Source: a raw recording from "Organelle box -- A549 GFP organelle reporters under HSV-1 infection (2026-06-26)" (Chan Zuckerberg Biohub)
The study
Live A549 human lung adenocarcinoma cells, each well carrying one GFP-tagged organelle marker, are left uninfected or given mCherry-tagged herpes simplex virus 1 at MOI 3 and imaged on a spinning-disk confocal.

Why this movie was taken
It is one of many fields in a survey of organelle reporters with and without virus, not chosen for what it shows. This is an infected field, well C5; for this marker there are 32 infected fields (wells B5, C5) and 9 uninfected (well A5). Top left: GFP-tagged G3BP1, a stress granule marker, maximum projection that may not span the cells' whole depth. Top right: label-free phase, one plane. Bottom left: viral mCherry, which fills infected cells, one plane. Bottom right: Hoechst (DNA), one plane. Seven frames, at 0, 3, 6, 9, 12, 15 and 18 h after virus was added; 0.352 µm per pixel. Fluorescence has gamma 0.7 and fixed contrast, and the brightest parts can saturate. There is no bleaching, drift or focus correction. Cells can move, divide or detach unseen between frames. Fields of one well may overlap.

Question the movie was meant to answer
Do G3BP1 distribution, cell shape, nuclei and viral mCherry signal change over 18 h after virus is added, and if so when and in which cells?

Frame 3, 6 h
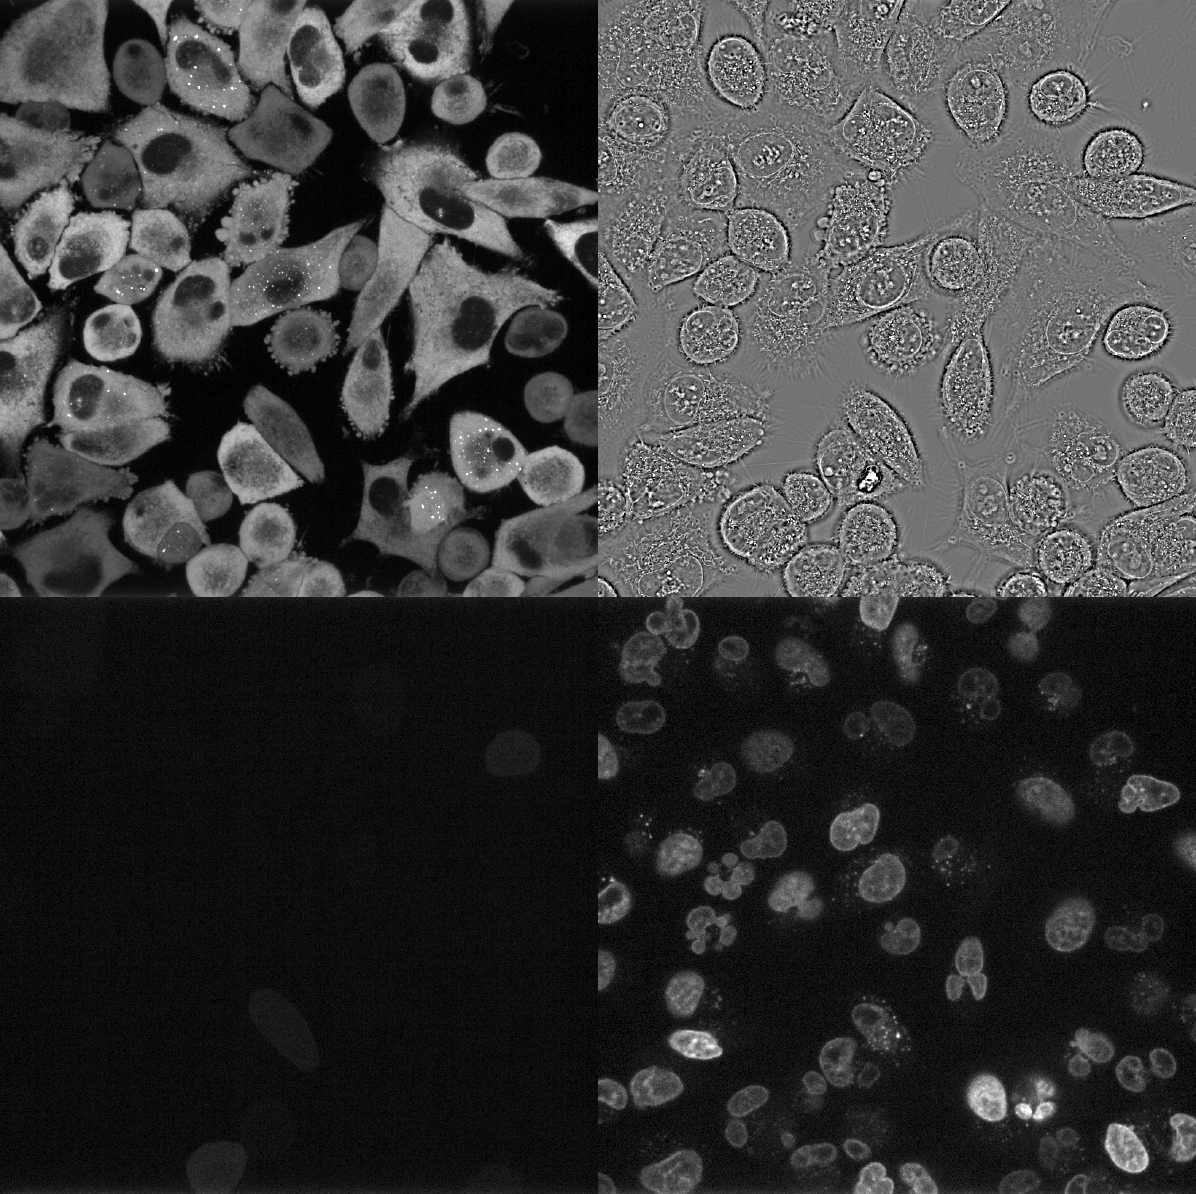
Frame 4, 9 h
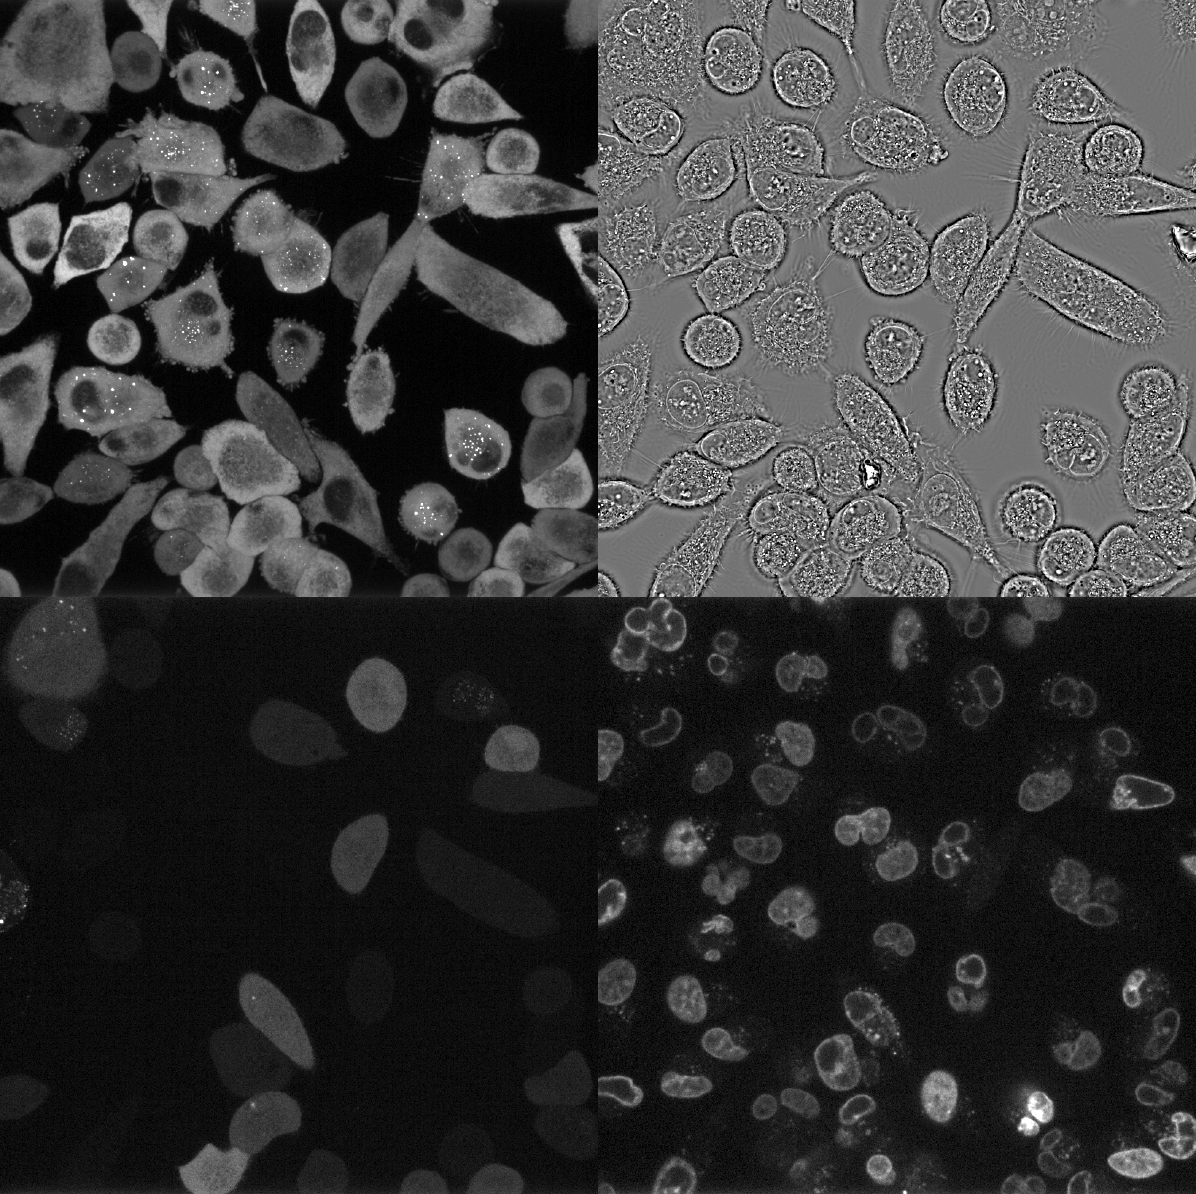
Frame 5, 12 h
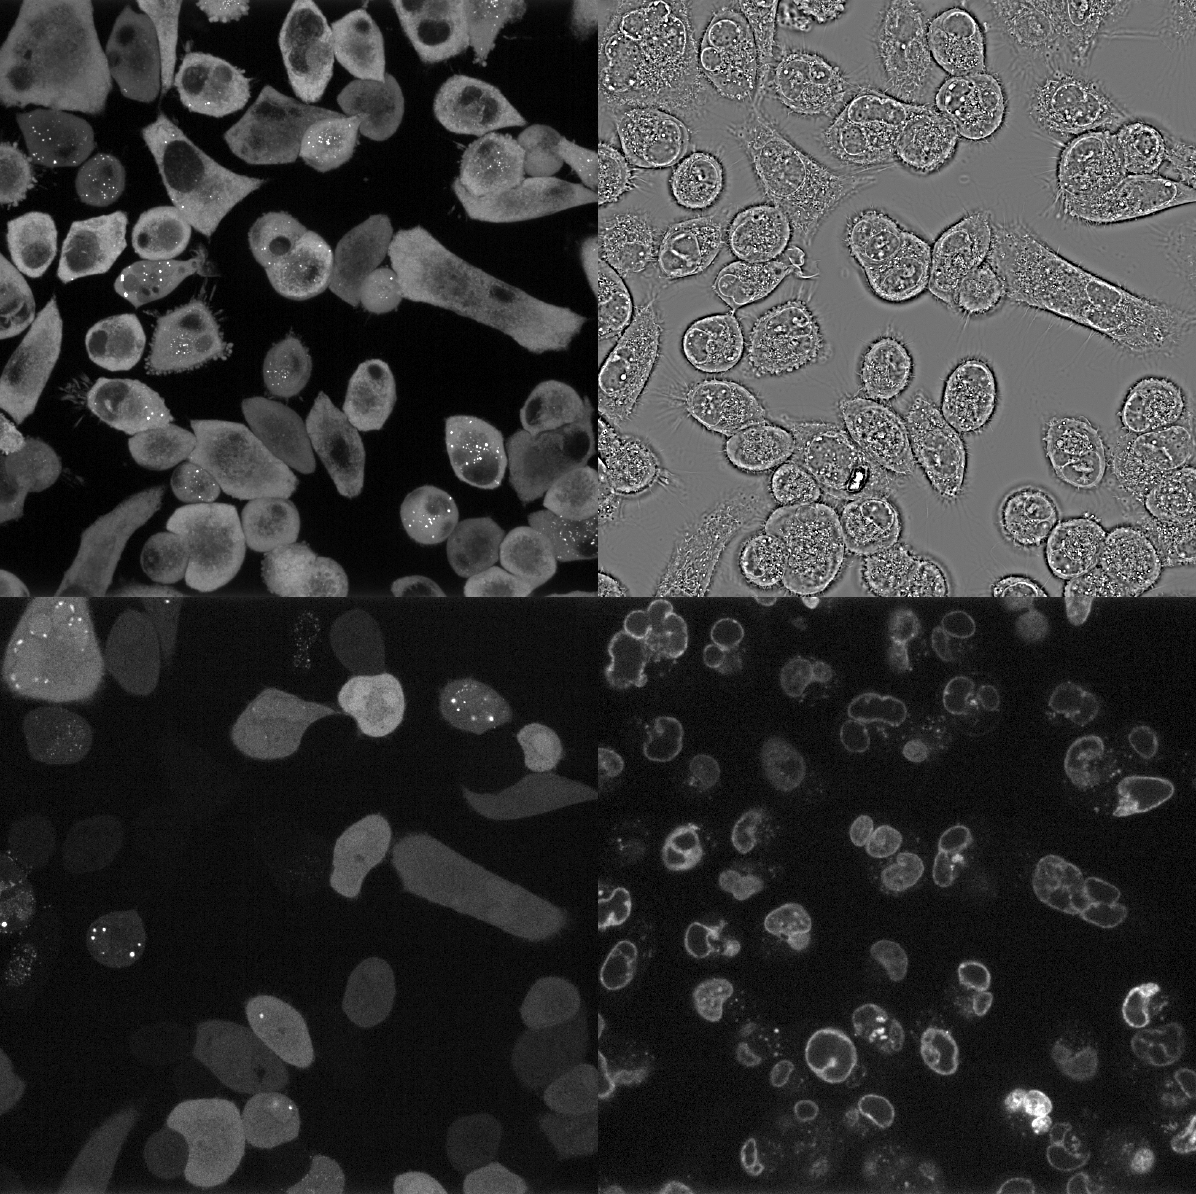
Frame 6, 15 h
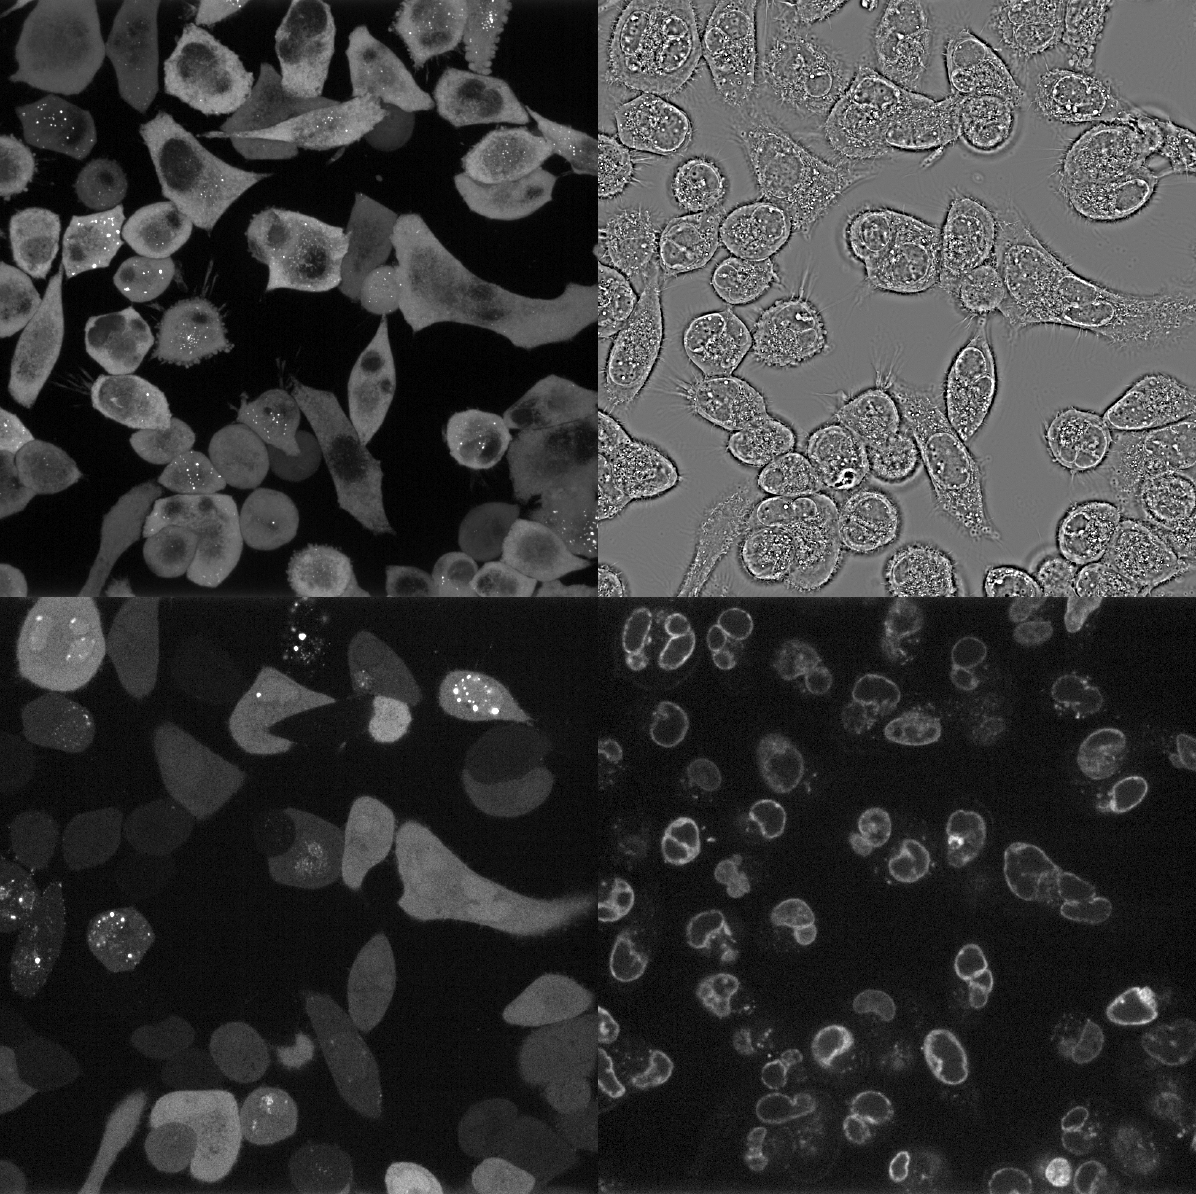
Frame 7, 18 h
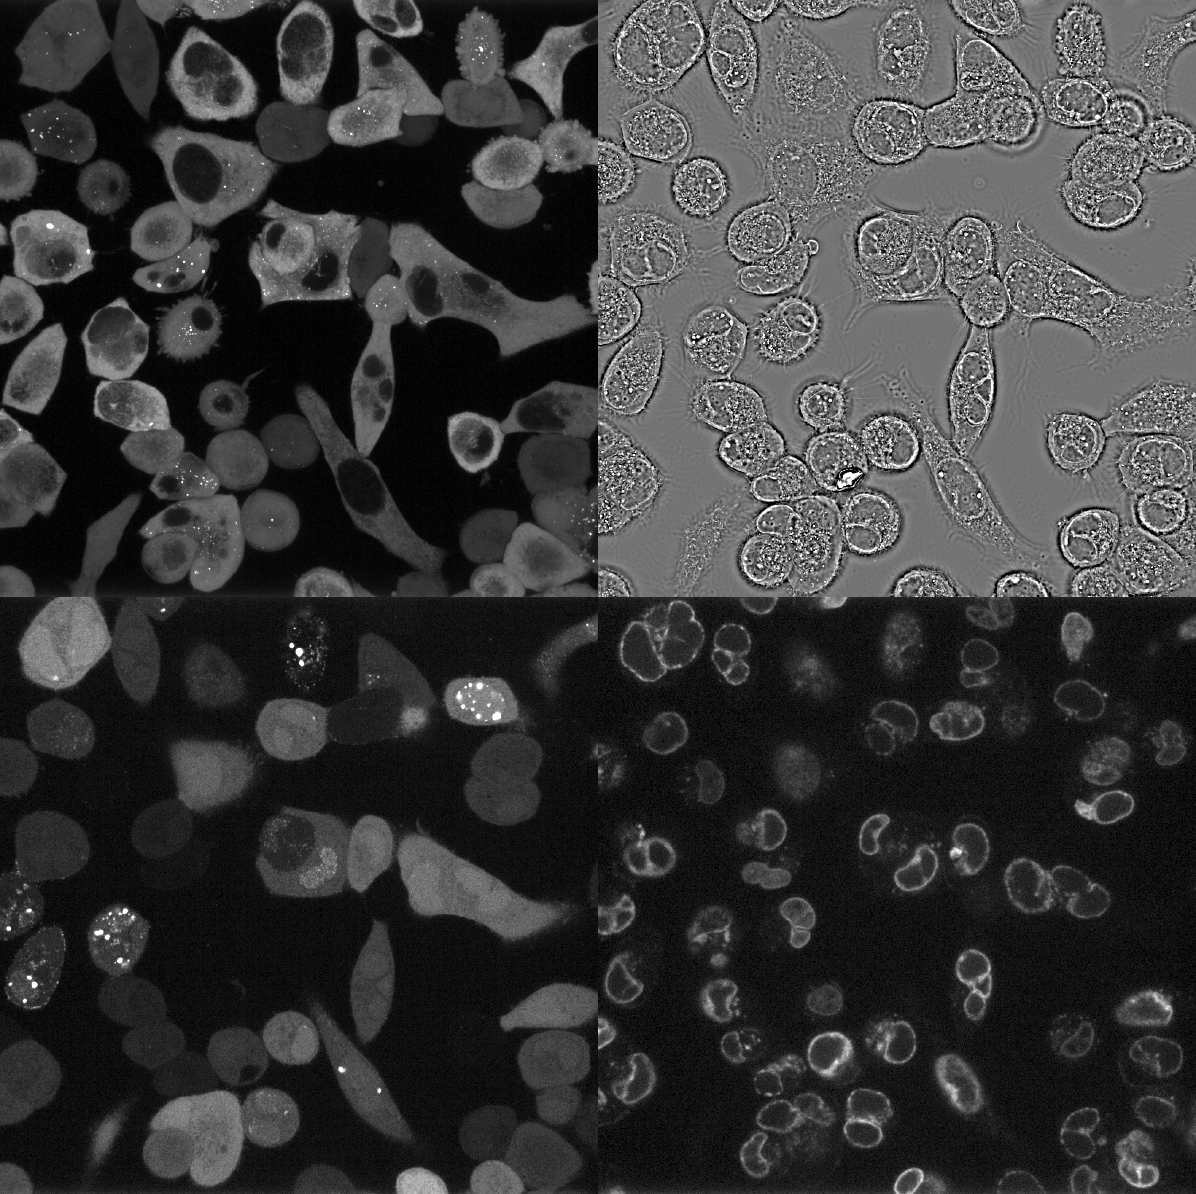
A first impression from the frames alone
A round, mCherry-poor cell ends up inside the outline of a respreading, infected neighbour. Seen: at 12 h two round cells sit side by side. By 15 h one has become angular and mCherry-positive and is indented by the other. By 18 h the round cell lies wholly within the angular cell's outline, keeps its own mCherry specks, excludes the host's diffuse mCherry in a single plane and lies beside a crescent-shaped host nucleus. Known: entosis, in which a cell invades its neighbour after losing matrix adhesion, makes round inclusions and crescent host nuclei. Inference: infection-driven detachment plus respreading of a neighbour could create cell-in-cell pairs, carrying virus or viral protein between cells without release. Simple wrapping or overlap remains possible.

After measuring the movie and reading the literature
Infected cell respreads and partly wraps a neighbour
In one pair of cells in a herpes-infected lung cancer culture, a rounded cell flattened out again between 12 and 18 hours and came to wrap most of the way round a rounder cell stuck to it, but a gap to the outside remained, so the movie does not show one cell inside another.

The tests that would decide this, a z-stack with a membrane label and an outside-only label, cannot be run on these movies. What follows is the geometry of one pair, in 1 of 4 infected fields.

In this HSV-1-infected field most A549 cells round up and some later flatten. At 9 and 12 h two rounded cells adhere. At 15 h the lower is angular and mCherry-positive, with a bay holding the upper cell. By 18 h it is a flat polygon and the upper cell is a dark, sharp-edged disc in its mCherry. The cells are distinct: mCherry is 20.1 in the disc and 37.8 in the host, background about 4, and each has a nucleus.

The claim that the round cell lies wholly inside does not hold in one plane or in projection. Just beyond its edge, host mCherry covers 40% of directions at 15 h and 69% at 18 h (64-72% over centre shifts). The GFP projection is more enclosed, 83-94%, but a gap at 205-220 degrees stays in every version. Projection can merge layers from different depths, so it may exaggerate enclosure; it may also miss the cell's full depth. The single mCherry plane cannot be produced by projection, but says nothing of host above or below.

Two suggested signs do not help. The host's nuclear solidity stayed at 0.94-0.96, and curved nuclei are common in this field (20% at 0 h, 33% at 18 h). The dark GFP over the round cell's nucleus is also uninformative, because the host's nucleus is dark under its own cytoplasm.

I favour lateral wrapping, about 60%: an infected cell respreads round an adhering neighbour. Incomplete entosis is the main rival at 27%, since enclosure was still rising when the movie ended. In adherent cells, entosis was shown with complete host cover and a vacuole (PMC5624876); neither is seen here.

Cause is untested, including any role of infection. Transfer of virus or protein is not shown: HSV-1 onset differs between cells by hours, and stray host light may add to the round cell's mCherry.

Recurrence is poor. A second pair in this field has 43-46% contact. None as enclosed was found in 3 other infected or 2 uninfected fields, and of the 24 top automatic hits only this pair qualified. Uninfected cells rarely round up, so their lack of pairs does not implicate the virus.

No paper accompanies the dataset. The remaining novelty is small: partial wrapping after rounding in an HSV-1 culture, seen once. The archive's full GFP and phase stacks could test the gap.

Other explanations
1. Entosis or other live cell-in-cell entry, incomplete at 18 h: about 27%. For: round inner cell, concave host, rising enclosure, earlier rounding. Against: gap still open, no vacuolar space, host nuclear solidity unchanged, no later frame.
2. Completed internalisation: about 7%. Against: the gap in both channels. A host covering too thin or dim to resolve is not excluded.
3. Vertical overlap or tilt, with the host partly under the round cell: about 6% as the sole cause. Against: the single mCherry plane shows exclusion with a sharp edge. It may contribute, since the projection looks more enclosed than the plane.
Transfer of virus or mCherry is not shown: the rise from 8.2 to 20.1 also fits the round cell's own delayed infection or stray host light.

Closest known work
Nearest: PMC5624876 (opened, matched passages): entosis in adherent A431 and MCF7 cells, 1.5-2% of cells; round inner cell, vacuole, peripheral crescent host nucleus, complete cover shown by scanning EM. Same: round cell in a concave host. Differs: uninfected, complete cover.
PMC8885815 (opened, matched passages): transient ROCK-dependent entrapment of MDA-MB-231 in RPE1 cells with gene transfer. Same: live cell held for hours. Differs: two cell types, no virus.
PMC7563411 (opened, matched passages): entosis criteria; vacuole and full enclosure not met here.
PMC5671993 (opened, matched passages): HSV-1 expression onset can differ by more than 3 h between cells.
PMC10165398, PMC8534218 (not opened, search entries only): rounding on partial detachment; look-alike cell-in-cell types.
Left as possibly new: only that the partial wrapping follows rounding in an HSV-1-infected culture, in one pair. No HSV-1 cell-in-cell report was found in searches of titles and abstracts.

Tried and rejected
The 93% contact score was rejected for counting the round cell's specks. The dark-disc search finds this pair (0.75) but is not specific: when restricted to discs containing GFP, 1 of the top 24 hits at 15-18 h is this pair and the other 23, viewed by eye, are round cells between several neighbours, gaps or overlaps. Hits below the top 24 were not viewed, so this is no frequency estimate. My earlier use of the dark nuclear hole as evidence against host cover was dropped, as the host nucleus shows the test is insensitive. The host nuclear curve as a sign of entosis was dropped. A check returned nothing and was rerun.

